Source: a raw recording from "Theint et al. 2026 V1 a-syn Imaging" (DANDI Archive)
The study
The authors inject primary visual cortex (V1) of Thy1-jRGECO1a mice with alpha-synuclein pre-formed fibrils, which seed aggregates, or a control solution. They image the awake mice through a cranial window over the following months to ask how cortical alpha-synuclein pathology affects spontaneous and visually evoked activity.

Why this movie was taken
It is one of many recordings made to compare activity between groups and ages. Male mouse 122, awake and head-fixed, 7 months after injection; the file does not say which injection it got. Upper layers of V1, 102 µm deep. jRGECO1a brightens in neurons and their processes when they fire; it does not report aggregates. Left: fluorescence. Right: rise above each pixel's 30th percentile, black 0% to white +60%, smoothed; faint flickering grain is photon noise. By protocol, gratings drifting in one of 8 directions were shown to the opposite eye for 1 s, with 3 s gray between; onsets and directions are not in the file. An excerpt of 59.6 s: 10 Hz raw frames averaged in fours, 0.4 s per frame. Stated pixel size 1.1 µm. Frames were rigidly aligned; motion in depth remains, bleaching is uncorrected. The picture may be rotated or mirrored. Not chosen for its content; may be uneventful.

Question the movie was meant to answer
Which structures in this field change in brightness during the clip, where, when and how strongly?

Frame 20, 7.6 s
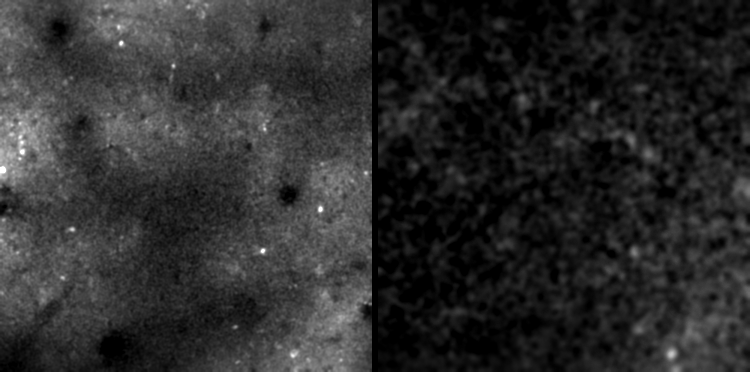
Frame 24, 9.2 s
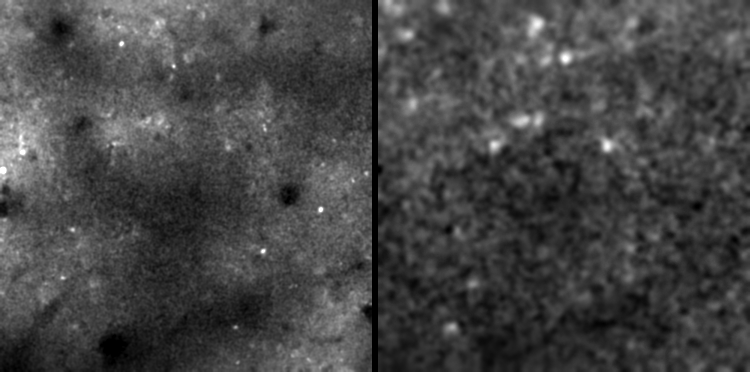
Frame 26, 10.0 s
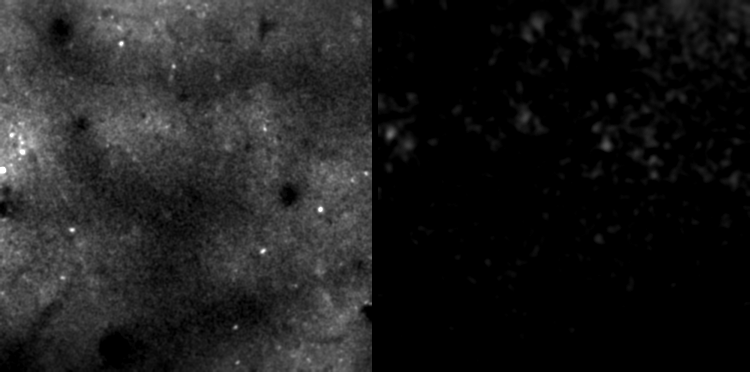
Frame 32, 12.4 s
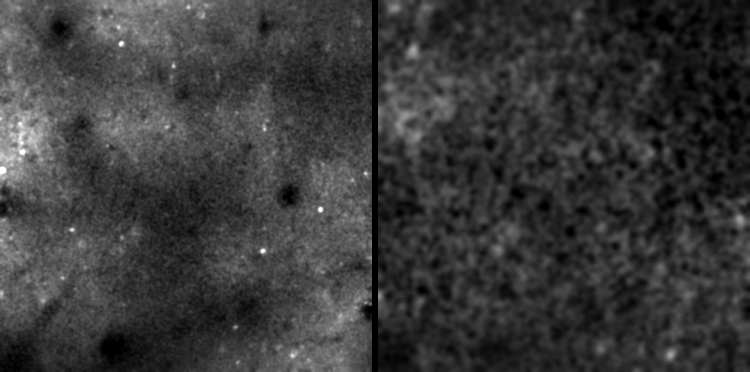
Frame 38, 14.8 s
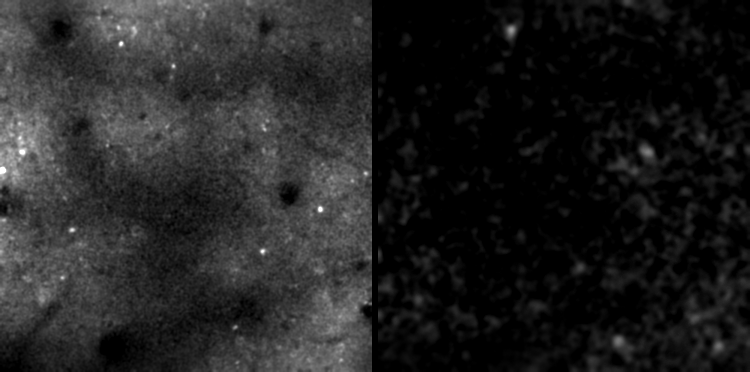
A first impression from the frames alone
The apparently irregular shared rises and lulls mostly fall at two fixed phases of the 4 s cycle. Seen, using times already in the notes: most shared rises fall about 0.8-1.6 s into each 4 s cycle (0.8-1.2, 5.2, 9.2, 12.8-13.2, 21.2, 37.2-37.6, 44.8 s) or 2.8-3.6 s into it (2.8, 6.8, 15.2-15.6, 19.2, 23.2, 35.2, 47.6, 50.8-51.2 s). Most lulls fall near 0-0.4 s (8.4, 28.0, 36.0-36.4, 48.4, 56.0-56.4 s) or 2.0-2.4 s (10.0, 22.0-22.4, 34.0, 38.0, 50.0, 54.4 s). The summary called the timing irregular; a better description may be a half-cycle rhythm of varying size. Inference: the mesh may respond to the grating and rebound during gray, with some cycles skipped by brain state or direction. The long quiet at 10.4-11.6 s and the lull at 43.2-43.6 s do not fit.

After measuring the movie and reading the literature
Visual cortex glow rises twice per stimulus cycle
In one 60-second recording, the background glow of a mouse's visual cortex tends to rise twice in each 4-second visual stimulus cycle across nearly the whole field, with one corner leaning towards the second rise, but the stimulus times are not recorded so the cause is untested.

Tests that could decide this were not possible: grating onsets, 10 Hz frames and a gray-screen recording are missing, and the source paper could not be opened.

What is seen is a weak rhythm in the mesh of fine neuronal processes. The field mean has its strongest line at 0.5 Hz, 18% of variance, with equal phase in both halves. Against random traces with the same short-term memory this gives p=0.0018 at the predicted frequency but only p=0.048 for any line. Rises and lulls cluster at 2 s (p=0.017 and 0.022). Counting peaks in windows is not specific: 19 of 23 fit at 2 s and 18 of 23 at 2.4 or 3.2 s. The first reader's two phases are therefore present, while 'mostly' overstates their regularity.

The rhythm is in tissue signal. Bright static puncta do not follow it (n=27), arguing against gain, absorption and field-wide depth motion. It is probably grating-driven, since four of five other movies have lines at one or both stimulus-related frequencies. The first rise has the same phase from recording start as the main rise in two other sessions of this mouse, though mice 284 and 285 differ from it. Two near-equal rises without a 4 s component in the mean occur in no other movie opened.

I first thought the double rise came from averaging two opposite regions. That is wrong. The 2 s component exceeds the 4 s one in 45 of 49 blocks, and leaving out the lower-right corner changes nothing: 19% at 0.5 Hz, p=0.0023. The double rise is field-wide, as first described.

The balance of the two rises does vary in space. The upper left favours the first and the lower right the second; the difference has the right sign in 14 of 15 cycles and replicates between halves in 7 of 7 and 8 of 8. Taken alone, neither region's preference is significant (11/15, p=0.13; 10/15, p=0.069), and even-cycle tests failed. Corner puncta are too few to exclude local depth motion.

Response and rebound remain possible but untested. Onset and offset responses of equal latency would be 1 s apart, not 2. Delayed V1 reactivation is known for brief flashes and neuropil responses to gratings are established. What may be new is the second neuropil rise and its uneven spread, in one mouse, one field and 15 cycles. Aliasing of 2-3 Hz signals by the four-frame average cannot be fully excluded. The injection is unknown, so nothing follows about alpha-synuclein.

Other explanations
1. Intrinsic slow rhythm or chance line: about 8%. For: one 60 s clip, any-line p only 0.048, no onsets. Against: stable phase, exact 4 s-related lines elsewhere, half-to-half map.
2. Laser, gain, absorption or screen light: about 2%. Against: static puncta do not follow; change scales with local brightness (relative slope 0.94-0.99 in eight brightness bins).
3. Depth motion tied to stimulus-evoked movement: about 8% for the field, higher for the corner. For: template similarity falls with the trace (r=-0.62), also expected from brighter neuropil. Against: puncta steady, lateral |r|<=0.11. In the corner the test is weak: 11 puncta, first-minus-second -0.03 +/-2.43% versus -3.71 +/-0.71% around them.
4. Actual 2 s stimulus period: about 4%. Against: 4 s map here, 0.25 Hz in other6.
5. Field average mixing opposite regions: rejected as the cause of the doubling.
6. Harmonic of one brief rise: possible in other4 and other3; poor here, as both rises exceed the lulls outside the corner (14/15 and 12/15 cycles, p<0.001 and p=0.003), in bins chosen from the same data.
7. Chance direction order: could bias which region favours which rise; directions unknown.

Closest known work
PMC5519560 (opened passages) is nearest: reliable, spatially coherent neuropil responses to moving gratings in mouse V1. Same: field-wide, grating-driven neuropil. Differs: 0.5-0.6 s gratings, OGB/GCaMP6s; passages read show no two-rise cycle. Left as possibly new: a second rise 2 s after the first and its regional imbalance.
PMC4537103 (opened passages): early and late V1 responses to 50 ms flashes, late peak 0.4-2 s. Same: delayed second activation. Differs: no evident delayed LFP response beyond 200 ms flashes, so a 1 s grating need not evoke it.
PMC9072422 (opened passages): ON/OFF domains in mouse V1; luminance-based and smaller, no 2 s delay.
PMC6181368 (opened passages): Thy1-jRGECO1a half-decay 110-180 ms, compatible with the fast falls.
PMC8643497 (opened passages): alpha-synuclein cortical imaging; passages read treat neuropil as contamination.

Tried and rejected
Rejected: my first reading that regional cancellation makes the 2 s beat. Gain, absorption, additive light, lateral shift and saturation (0.05% of pixels) do not explain the field rhythm. Peak counting proved non-specific to 2 s. Single-region contrasts failed in even cycles and over all cycles. other2 is negative on the field mean, weakly positive in the residual map. Checks had code errors; rerun as 19 and 20. Processing: the 0.4 s average divides 4 s exactly, so folding is clean, but a signal near 2 or 3 Hz would alias to 0.5 Hz. Averaging attenuates that and lulls often span several frames, but it cannot be excluded without 10 Hz data. The excerpt holds only 15 cycles. Two-photon sectioning gives no projection, but the display is 8-bit, smoothed and contrast-clipped. Normalising each region to its mean, and removing the field mean in a check, makes regional differences relative.

